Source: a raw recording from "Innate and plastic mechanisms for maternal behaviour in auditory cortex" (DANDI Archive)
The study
Virgin female mice can learn to retrieve isolated, calling pups while co-housed with a mother and litter. The authors imaged calcium in excitatory or inhibitory neurons of auditory cortex while playing tones, pup calls and altered calls, to ask how much of the cortex's sensitivity to pup calls is innate and how experience and oxytocin shape it.

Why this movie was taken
It belongs to a series imaging inhibitory neurons at baseline, at first retrieval and 24 h later. Mouse NV28 (C57BL/6), a co-housed virgin, was imaged in vivo 24 h after she first retrieved pups. Pitch-shifted versions of a pup call were played; the session label suggests call 61f, listed as prototypical, shifted by 3, 6 and 9 semitones (our reading). Sound times are not stored. One grey two-photon panel: a cell brightens as calcium rises with firing; the indicator is not named. About 3.9 frames per second, 59.14 s, from raw frames 619-852 of 980, so 0 s is not the recording's start. Running mean of 3 frames (0.8 s), slight smoothing, fixed contrast, enlarged 1.5-fold; motion and bleaching uncorrected. Scale unknown; the picture may be rotated or mirrored.

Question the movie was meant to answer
Do inhibitory neurons change their calcium signal while pitch-shifted pup calls are played, and if so which cells, when and how strongly?

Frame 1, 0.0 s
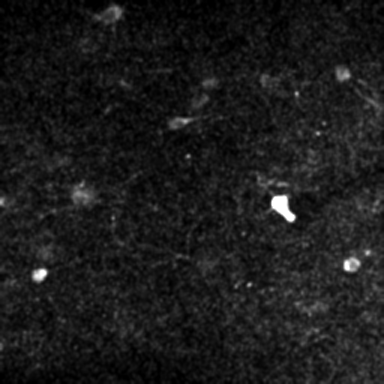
The tissue is the auditory cortex of a living virgin mouse that began retrieving pups a day earlier, and the labelled cells are its inhibitory neurons, the sparse minority that releases GABA onto excitatory cells and onto each other. Sound reaches them through thalamic and local excitatory inputs; when they fire, calcium enters through voltage-gated channels and the indicator brightens, typically fading over a second or so, more slowly than the spikes. In earlier work, inhibition matched to excitation sharpened pup-call responses in experienced females, with oxytocin helping to shift that balance. Shifting a call's pitch while keeping its rhythm asks how broadly these cells accept call-like sounds.

About a dozen scattered somata are visible, some with a tapering dendrite, amid dim neuropil. One cell near the right edge has a bright rim and darker centre, as expected when the indicator is kept out of the nucleus. The brightest body, with a thick stub, is saturated, so further rises there would be hidden; it may be firing strongly, but heavy expression or poor health could look the same. Likewise, the compact bright cell on the opposite side cannot be called active from one frame. This is a starting level, not a known silent baseline, since recording began earlier and sound times are missing.

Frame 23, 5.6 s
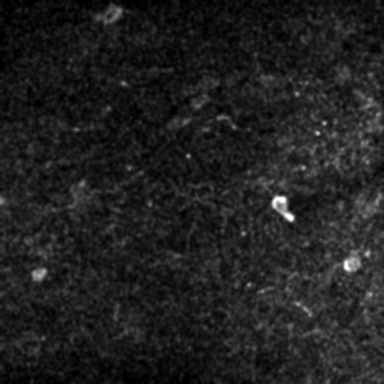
Several inhibitory neurons lose signal together in the first second and a half, probably as calcium from firing at or before the start of the clip is cleared. The saturated cell leaves its clipped level and loses at least a third of its signal by 1.8 s, and its dark centre now shows, so the indicator is largely kept out of its nucleus, which weakens the poor-health reading. The compact cell, the branched cell, the elongated soma nearer the centre and the soma beyond the saturated cell each fall by about half or more, while the ring-shaped cell falls only slightly.

Calcium clearance fits best, because fine puncta near these cells hold their brightness until about 1.5 s; a change of depth should dim them too. Between about 1.8 and 2.5 s the tissue also shifts slightly sideways and puncta dim, so a small movement then adds to the change.

From about 3.8 s the neuropil above and beside the brightest cell grows brighter without a matching somatic surge. Calcium may be rising in inhibitory dendrites and axons there, or the plane may have tilted. Neither change can be assigned to a call.

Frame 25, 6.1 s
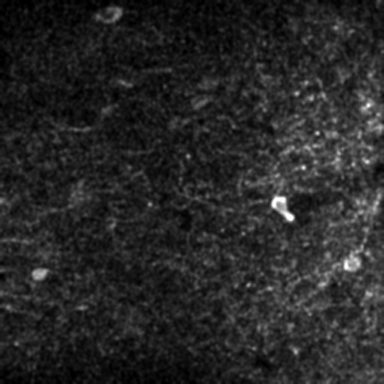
The inhibitory network's dendrites and axons brighten across the whole field within half a second while most somata stay nearly steady, as a shared calcium rise in fine processes would produce. By 6.1-6.4 s every part of the neuropil is brighter than at 2-4 s, typically by more than half, and small puncta keep their brightness, so the plane has probably not moved far. A shift in depth would be expected to brighten some patches and darken others. In other cortex, neuropil signals pool many processes and fluctuate together over at least 200 micrometres [PMC5519560].

The ring-shaped cell shows a beaded process, probably one of its dendrites, running away from its upper side, and a second seems to extend from the opposite side. Its soma does not brighten, so it is not clearly part of the activity. Some depth change probably mixes in: a curved fibre nearer the centre and a short segment below the ring-shaped cell fade as thin fibres appear on the far side.

The few somata in the plane are a small sample of the cells that supply this neuropil. Sound or arousal could drive the rise, but no call response can be claimed.

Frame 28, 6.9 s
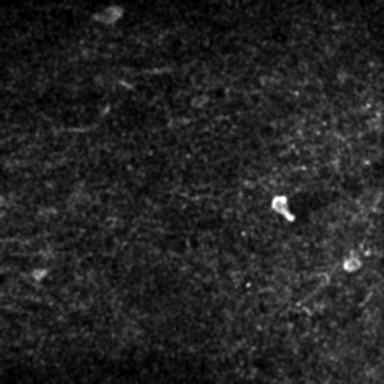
The shared brightening of inhibitory dendrites and axons fades within about half a second, fast but possible for calcium clearance in thin processes with little volume. The neuropil above and beside the saturated cell peaks near 6.4 s and is clearly lower by 6.9 s, falling across the whole field rather than in one patch. The ring-shaped cell loses the beaded dendrite above it while its soma stays bright.

A small change of depth probably accompanies this. A hooked process now stands out below the ring-shaped cell, the top-edge cell's dark nucleus fills in, as expected if the plane grazes cytoplasm above or below it, and one punctum near the centre dims by about a third although others hold. The compact cell becomes smaller, dimmer and more angular, through defocus, falling calcium or both.

The saturated cell turns the other way and starts to brighten at the end of the interval, just as the neuropil fades. No change can be assigned to a call.

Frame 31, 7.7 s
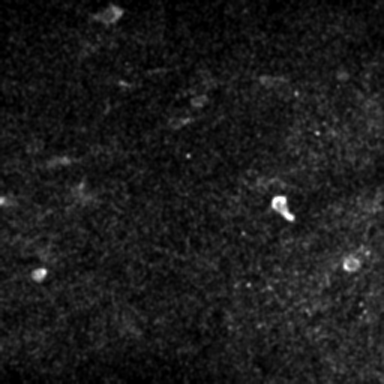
Several inhibitory cell bodies brighten about a second after the shared neuropil rise, as that rise fades. The saturated soma climbs by about a third from 6.7 s to a peak near 7.4 s and is still high at 7.7 s. The compact cell regains a round, bright profile, a spindle-shaped cell emerges, and a body at the edge on the compact cell's side more than doubles. Activity in fine processes followed by somata would give this order; in striatal cholinergic interneurons, neuropil activation likewise precedes the somatic signal [PMC6338468].

The tissue may also be settling at a slightly different depth. The thin fibres and the hooked process below the ring-shaped cell fade, several faint somata on the far side of the saturated cell sharpen, and the ring-shaped cell shows a more even rim around a darker nucleus without brightening. A pure return to a soma-rich depth is possible, but puncta elsewhere hold steady, so movement alone is not established.

The ring-shaped cell's lack of a rise shows that any activity is selective. Without sound times, no call response can be assigned.

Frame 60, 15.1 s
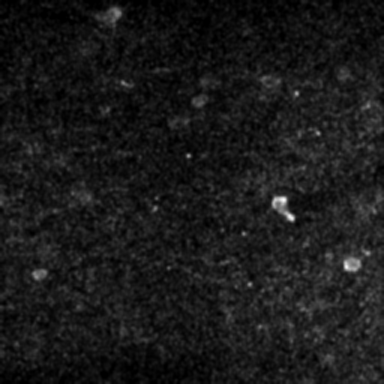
The inhibitory network goes through one brief, widespread brightening near 10.2 s that probably reflects shared activity. Neuropil rises by about a fifth across nearly the whole field, its fine pattern is largely preserved and small puncta do not fade, so common excitatory drive, from sound or arousal, explains it better than a new depth. The cells join in sequence: the ring-shaped cell rises by about a quarter near 9.7-10.0 s, the saturated cell peaks near 10.2 s, and the compact cell, the branched cell between it and the centre, and the small soma nearer the centre peak at about 10.5-10.7 s. The branched cell, faint at 9.2 s, triples and shows its arms. Most of the neuropil rise is gone by 11.3 s.

A movement follows. Between about 11.5 and 12.3 s the saturated cell falls to roughly half, puncta dim together and the tissue shifts slightly sideways, then partly returns, as a brief jerk of the brain would produce. A short process below the ring-shaped cell stands out at 13.8 s, then disappears, and the compact cell ends clearly dimmer, through lower calcium or defocus. No change can be tied to a call.

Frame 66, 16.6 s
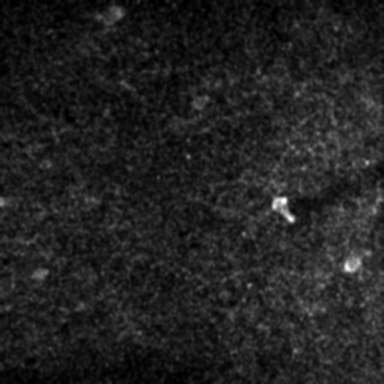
The inhibitory dendrites and axons around the saturated cell brighten again from about 16.1 s, probably with calcium, while movement may dim some somata. Nearly all of the neuropil gains about a fifth by 16.6 s and no part loses signal, which a shared rise in fine processes explains more simply than a new depth.

Somata do not follow as a group. The faint ring-like soma and its neighbour on the far side of the saturated cell are already fading by 15.9 s and are nearly gone by 16.6 s, and the compact cell also dims, while the edge body on the compact cell's side returns. The ring-shaped cell's rim becomes a thicker crescent around a clearer dark nucleus, as a new slice through the soma would give, without a clear surge. A small shift in depth therefore probably accompanies the neuropil rise.

The brighter neuropil outlines a dark band beside the saturated cell, probably an unlabelled blood vessel or its shadow. The rise could be spontaneous, arousal-related or sound-driven, and no call response can be assigned.

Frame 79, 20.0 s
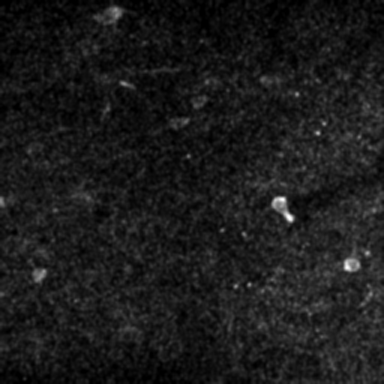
The saturated inhibitory neuron brightens briefly near 17 s, a candidate for firing on top of continued neuropil activity. Its soma rises from 16.6 s to at least one and a half times its usual level at 16.9-17.4 s, the stub brightens with it, and both have begun to fade by 18 s. Puncta do not fade as a group, so a change of depth does not easily explain it, although clipping hides the true peak and a small sideways shift occurs near 17 s.

Neuropil stays bright through 17.7 s. Near 18.4-18.9 s a second rise lights fine processes across the tissue, including a thin branch above the saturated cell and a straight fibre on its far side, and by 20.0 s most have faded. Calcium in dendrites and axons probably contributes, since most of the field rises and almost none of it falls, but the sharp fibres suggest that the plane has also moved slightly.

The compact cell dims to about 17.5 s and then recovers, and the ring-shaped cell's crescent closes into a ring without a clear surge. No call response can be assigned.

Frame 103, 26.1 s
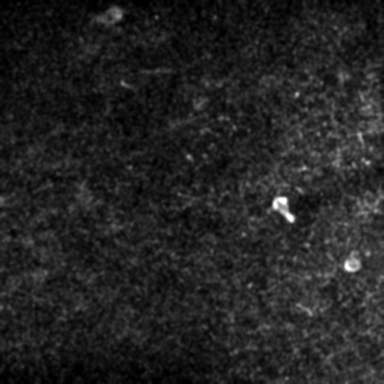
The inhibitory tissue stays quiet for about four seconds, then moves slightly, and its dendrites and axons begin to brighten together. Until 24.1 s the small soma nearer the centre and its elongated neighbour only fade and resharpen, and the ring-shaped cell keeps its rim. Near 25.6 s the tissue shifts a little sideways, puncta dim, and the compact cell and elongated soma almost vanish, as a brief displacement would produce.

The neuropil then rises across the field and is clearly brighter by 26.1 s, while the puncta are still slightly dim. Movement first and neuropil second is the order expected if a body movement or a moment of arousal raises activity in inhibitory processes. In other mice, small spontaneous twitches come with activity changes in some auditory cortex neurons [PMC13326863]. That a twitch happened here is a guess.

The saturated cell brightens by more than half from 24.1 to 26.1 s. Its own firing could add calcium, though a fuller slice through the soma is possible because the plane is moving. The ring-shaped cell gains a small loop beside its soma without a clear surge. No call response can be assigned.

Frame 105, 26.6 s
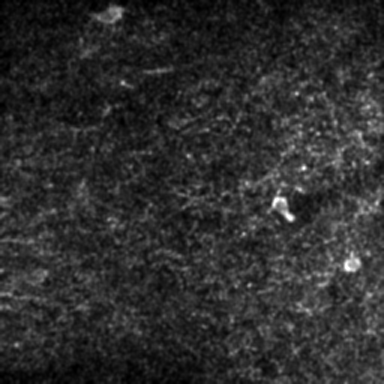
The inhibitory network's dendrites and axons light up across the tissue, the strongest shared neuropil rise so far and probably a network-wide rise in calcium. By 26.6 s every part of the field is brighter than before the movement, typically by about two-thirds, and the puncta that dimmed just before are back to normal, so the plane has largely returned while the signal keeps rising. Long thin fibres cross the side opposite the ring-shaped cell, and a beaded strand runs through the neuropil toward the saturated cell. Few structures vanish.

The somata do not share a strong burst. The saturated cell loses some of its fullness, with a greyer centre and shorter stub, while a thin process appears at its upper side. The ring-shaped cell's nucleus partly fills in without a clear surge, and the loop noted at 26.1 s resolves into a short, straight process rising from its soma, so it was probably the base of its own dendrite. The active processes may belong mostly to cells outside this plane. Arousal or sound could drive them, but no call response can be assigned.

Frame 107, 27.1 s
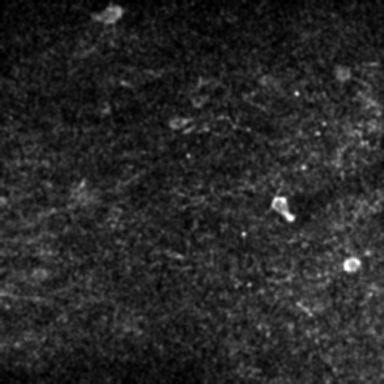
The shared signal in inhibitory dendrites and axons begins to fade, as calcium clearance from fine processes would produce, while a few somata come up behind it. The neuropil above the saturated cell dims stepwise through 26.9 s to 27.1 s, and its beaded strand breaks up. At the same time a faint soma beyond it emerges and the elongated soma nearer the centre gains a clear outline and process.

These somata could be gaining calcium about half a second after the neuropil, or the plane could be settling at a slightly different depth. Puncta are also sharper than usual at 27.1 s, so better focus probably contributes.

The ring-shaped cell loses its short upper process as its rim closes into a ring around the nucleus and brightens by about a quarter. A slice nearer its equator fits, though a modest calcium rise cannot be excluded. The saturated cell keeps its thin upper process and changes little. No call response can be assigned.

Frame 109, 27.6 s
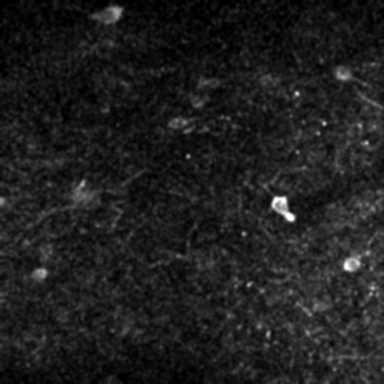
More inhibitory cell bodies brighten as the neuropil signal is cleared, the second time this order appears after 6.1-7.7 s. The compact cell and the soma beyond the saturated cell strengthen stepwise through 27.4 s to 27.6 s, the compact cell regaining its round profile and the other soma reaching nearly three times its usual level with a process extending outward. The branched cell and the saturated cell also gain signal. Somatic calcium building up behind activity in processes would give this sequence.

Movement is not excluded. Curved fibres appear between the compact cell and the centre, a long fibre on the compact cell's side vanishes, and above the saturated cell the short process gives way to a kinked one, perhaps another stretch of its dendrite. A soma and its process arriving together would fit either backpropagating spikes or a passing depth.

The elongated soma nearer the centre dims slightly and the ring-shaped cell's rim becomes uneven without a surge, so any activity is not shared by all cells. No call response can be assigned.

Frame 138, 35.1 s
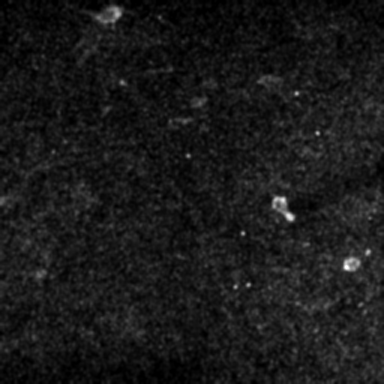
The inhibitory tissue settles within about a second and then stays fairly quiet, with no strong network-wide burst. By 28.9 s the curved fibres near the centre and the kinked process above the saturated cell are gone, and the soma beyond it fades with its own process, nearly vanishing by 30.2 s. Cell body and process disappearing together, much as they arrived, fits calcium clearance through a whole cell or a passing depth.

The ring-shaped cell brightens modestly, by about a quarter, from about 31.2 to 32.2 s and then returns. Its rim and centre rise together and the neuropil rises slightly with it, so a little firing is possible, but depth cannot be excluded.

Slower changes run underneath. The compact cell dims over several seconds to a faint patch, while the saturated cell also dims and shows a darker nucleus by 35.1 s. Falling calcium could contribute to both, but so could slow drift. The top-edge cell goes the other way: its rim closes around a dark nucleus and a thin process, probably a dendrite, appears by 35.1 s, so depth is probably still shifting. No call response can be assigned.

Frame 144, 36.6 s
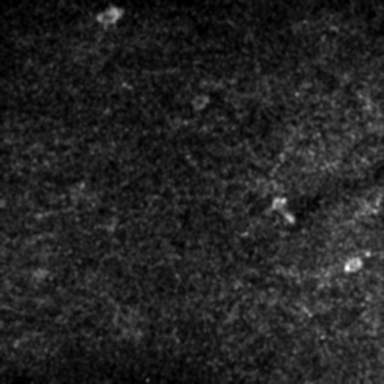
A brief movement of the brain shifts the inhibitory tissue, and a shared brightening of its dendrites and axons follows. Losses come first: small puncta, probably boutons or processes cut across, fall to about half their brightness by 35.8-36.1 s, the saturated and ring-shaped cells dim, and the elongated soma nearer the centre fades as the tissue shifts slightly sideways. From 36.1 s the neuropil on both sides of the presumed vessel brightens, and by 36.4 s a beaded strand, probably a dendrite or axon, leads toward the saturated cell. Smoothing over three frames may make an abrupt step look gradual.

The losses are displacement, since calcium clearance would not dim so many unrelated structures at once. The neuropil rise is probably partly calcium, because it spreads across the field while the puncta are only beginning to recover. The order matches 25.6-26.6 s, as if a movement or arousal preceded the activity.

The saturated cell loses its open ring and becomes irregular, with a thin process at its side, and its stub dims then partly recovers. The ring-shaped cell's nucleus fills in and the top-edge cell loses its thin process, probably as new slices. No soma shows a sustained surge, and no call response can be assigned.

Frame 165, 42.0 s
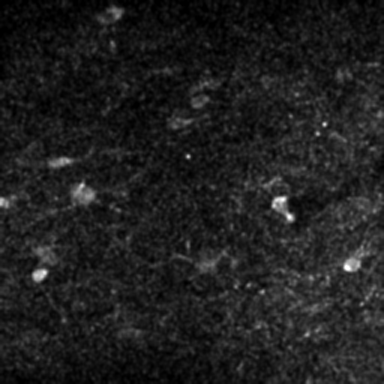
Two inhibitory neurons brighten one after the other behind the neuropil rise, the clearest candidates yet for real firing. Neuropil peaks near 37.1 s. The saturated cell then rises nearly threefold, to its clipped limit, between 37.1 and 38.1 s, until soma and stub are uniformly bright, with a thin process, probably a dendrite, leading from its upper side. It has lost about half by 39.1-39.4 s. Calcium influx followed by clearance fits: soma and stub rise together and keep their outline while the neuropil darkens. The ring-shaped cell climbs later, doubling to a peak near 40.0 s and returning by 41.5 s, in rim and centre alike. Puncta hold steady through both events, so neither is easily explained by depth.

The soma beyond the saturated cell and its process appear between these peaks, near 39.1 s, and the neuropil gains a second, smaller rise near 40 s. The staggered peaks suggest that activity is passed through different cells rather than shared at once.

Between 41.0 and 42.0 s the compact, spindle-shaped, branched and elongated cells and the edge body emerge together, as the ring-shaped cell dims; a depth change on that side or shared drive could explain it. Without sound times, no brightening can be called a response to pup calls.

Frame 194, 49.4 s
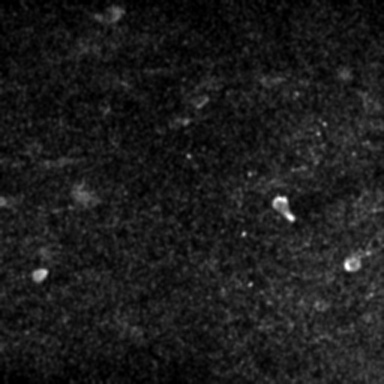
The inhibitory tissue makes a trip through depth and back, so many brightness changes in its cells do not establish new firing. The spindle-shaped and branched cells that emerged by 42.0 s fade by 43.3 s. By 45.6 s scattered puncta have fallen to about half, the saturated cell's stub has dimmed and the ring-shaped cell has lost its rim, becoming a small wedge brighter on one side. By 48.1 s puncta, compact cell, rim and dark nucleus return together, with a short process, probably a dendrite, beside the ring-shaped cell. Calcium clearance would not be expected to reshape a soma and restore it.

Some changes do not follow this displacement. The compact cell more than doubles between 43.0 and 44.5 s while the puncta change little, so it may have fired. The small soma nearer the centre and the branched cell are bright near 46-47 s, when the puncta are still recovering.

The ring-shaped cell's nucleus fills here without any rise, so a filled centre alone reflects depth. At 40.0 s rim and centre doubled together while the puncta held, which this episode does not reproduce. By 49.4 s neuropil and several somata fade again, and no call response can be assigned.

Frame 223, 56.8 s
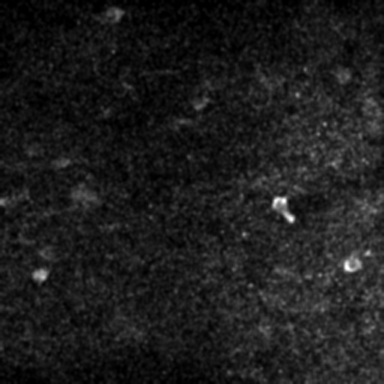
The saturated inhibitory neuron probably fires again, and this time other cells brighten with it. Between 52.5 and 53.5 s its soma and stub brighten together, the soma more than doubling to its clipped limit, and its dark centre fills. It peaks near 53.5-54.0 s and has mostly faded by 55.6 s, as calcium entry followed by clearance would produce. The cell keeps its outline, puncta hold steady and the ring-shaped cell stays nearly unchanged, so a uniform depth shift explains this poorly.

The edge body on the compact cell's side more than doubles, peaks slightly later, near 54.2 s, and decays over about two seconds. The compact cell, already bright from 50.7 s, peaks near 53.7 s, and the elongated soma nearer the centre gains signal too. Shared drive to several inhibitory cells is plausible but unproven.

A fine forked process, probably the saturated cell's dendrite, is faint above the soma at 52.0 s, clearest at 53.3-54.0 s and nearly gone by 55.6 s; backpropagating spikes could add calcium there.

By 56.8 s the compact cell and many puncta fade as neuropil beyond the saturated cell brightens, so a movement is probably beginning. Without sound times, the firing cannot be tied to a call.

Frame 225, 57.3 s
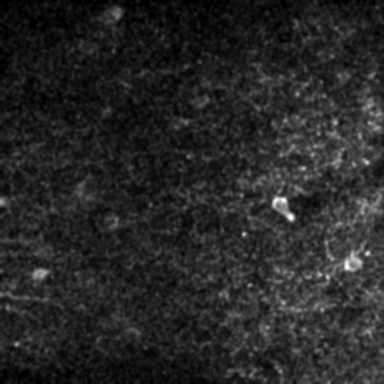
The inhibitory dendrites and axons brighten across the tissue within half a second of a small movement, again probably with calcium added to some change in depth. By 57.3 s nearly all of the neuropil is brighter, typically by about a third, while puncta that dimmed at 56.5 s are only beginning to recover.

The ring-shaped cell shows the processes clearly: by 57.1 s a short one rises from its soma and a thin curved one appears beside it, both clearer at 57.3 s, while its nucleus partly fills without a surge. The short process resembles the one at 26.6 s, which supports its being the cell's own dendrite, visible when neuropil is brightest.

Cells also trade places, so the depth has probably changed more than at 26.6 s. The spindle-shaped cell and the faint soma beyond the saturated cell fade, while a small ring-like soma emerges on the compact cell's side and a long straight fibre strengthens below the compact cell. Calcium alone would not explain this exchange. The saturated cell's centre stays grey, so its earlier firing does not visibly resume. No call response can be assigned.

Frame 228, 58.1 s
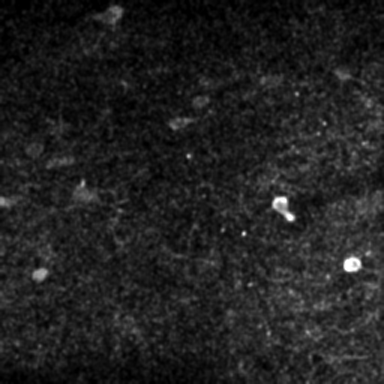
The ring-shaped inhibitory neuron probably fires as the neuropil signal fades. Its rim and centre nearly double between 57.3 and 58.1 s, far above the level it holds through most of the clip, while puncta beside it stay steady. A slice nearer the cell's equator would thicken the rim, as at 27.1 s, but that slice was much dimmer. Its short dendrite and the curved process fade from 57.6 s and are gone by 57.9 s. The order, neuropil first and soma about a second later, repeats that of 37-40 s.

The saturated cell gains signal more modestly over the same second; its stub lengthens and brightens but its centre stays grey, so a small calcium rise is possible and strong firing is doubtful.

Elsewhere depth may contribute. The neuropil darkens and the long fibre below the compact cell vanishes, while the compact cell rounds up and the elongated soma, the branched cell and the soma beyond the saturated cell emerge. The clip is almost over, so little time remains to follow the decay. No call response can be assigned.

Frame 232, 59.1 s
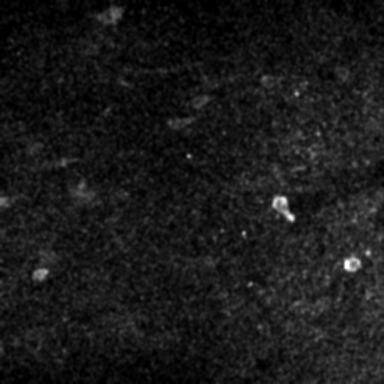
The ring-shaped inhibitory neuron loses signal just after its bright 58.1 s state, as calcium clearance after a brief burst would predict. Its thick rim holds through 58.4 s, then thins stepwise to 59.1 s, giving back most of the rise within about a second, while the nucleus shows as a wider grey centre. Puncta keep their brightness meanwhile, so firing is now the more likely reading. The saturated and compact cells and the edge body also dim, the soma beyond the saturated cell shrinks to a faint ring, and fine fibres below the ring-shaped cell disappear; shared clearance could explain this, though a thin fibre emerging on the far side suggests that depth is still shifting a little.

Overall, the saturated cell's rises near 38.1 and 53.7 s are the best candidates for firing, with its smaller one near 17 s and the ring-shaped cell's at 40.0 and 58.1 s close behind. Without sound times or motion correction, the clip cannot show whether any inhibitory neuron responded to the shifted calls.

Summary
Auditory-cortex inhibitory neurons release GABA to restrain excitatory cells and one another. When they fire, calcium enters and the indicator brightens, then fades as calcium is cleared. Here their dendrites and axons brighten across almost the whole field several times, most strongly near 6.4, 26.6, 37.1 and 57.6 s and more weakly near 10.2 s. At the strongest peaks the neuropil gains about a third to two-thirds, almost nowhere falls, and fades within one to two seconds, so these are probably shared calcium rises. Some somata brighten about a second later.

Movement is mixed in. Brief sideways shifts, with dimming of small puncta, precede the rises near 26, 37 and 57 s, and clear displacements occur near 12, 36 and 45.6 s. Somata and fibres that swap in and out then are best explained by depth.

Single cells also stand out. The saturated cell's soma and stub rise and fade together, peaking near 17.2, 38.1 and 53.7 s, and it also decays from a bright state at the start. The ring-shaped cell nearly doubles near 40.0 and 58.1 s while puncta hold steady. After about 41 s the compact, branched and spindle-shaped cells stay brighter than before, through activity or slow drift on that side.

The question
The movie answers part of it. Inhibitory neurons do change their calcium signal during the session, but it does not show that shifted calls cause this. The best somatic events are the saturated cell's at 37.1-39.4 and 52.5-55.6 s, with rises of at least two- to threefold, and the ring-shaped cell's at about 38-41.5 and 57.3-59.1 s, with rises of nearly twofold. The saturated cell's peaks are clipped, so its figures are minimum values. The compact cell and edge body also more than double at times, less clearly apart from movement. The neuropil rises suggest that many inhibitory processes are active together. Without sound times, any of this could be spontaneous or linked to arousal, and neither a response nor a lack of response to any pitch can be claimed.

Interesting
1. Neuropil brightness tends to rise about a second after the tissue moves. A twitch or change in arousal may both shift the brain and drive inhibitory processes; in other work spontaneous twitches come with activity in some auditory cortex neurons, and sounds can also trigger them [PMC13326863]. I am fairly confident of the order, but the cause is a guess. Filming the mouse, logging sound times and imaging a calcium-insensitive fluorophore in the same cells would test it.

2. Fine processes brighten before somata. In striatal cholinergic interneurons the neuropil signal also leads the somatic one [PMC6338468], so this may be the pooled activity of many unseen cells. A depth movement that passes fibres and then somata could mimic it; depths of several micrometres can shift in behaving mice [PMC7318612]. Fast imaging of several planes would separate these.

3. The saturated and ring-shaped cells stay brighter than most neighbours. They could fire tonically, belong to a particular inhibitory subtype, or simply express more indicator. Their brightness is clear, its meaning is not. Targeted electrical recording, an expression reference and later staining for parvalbumin and somatostatin would separate these.

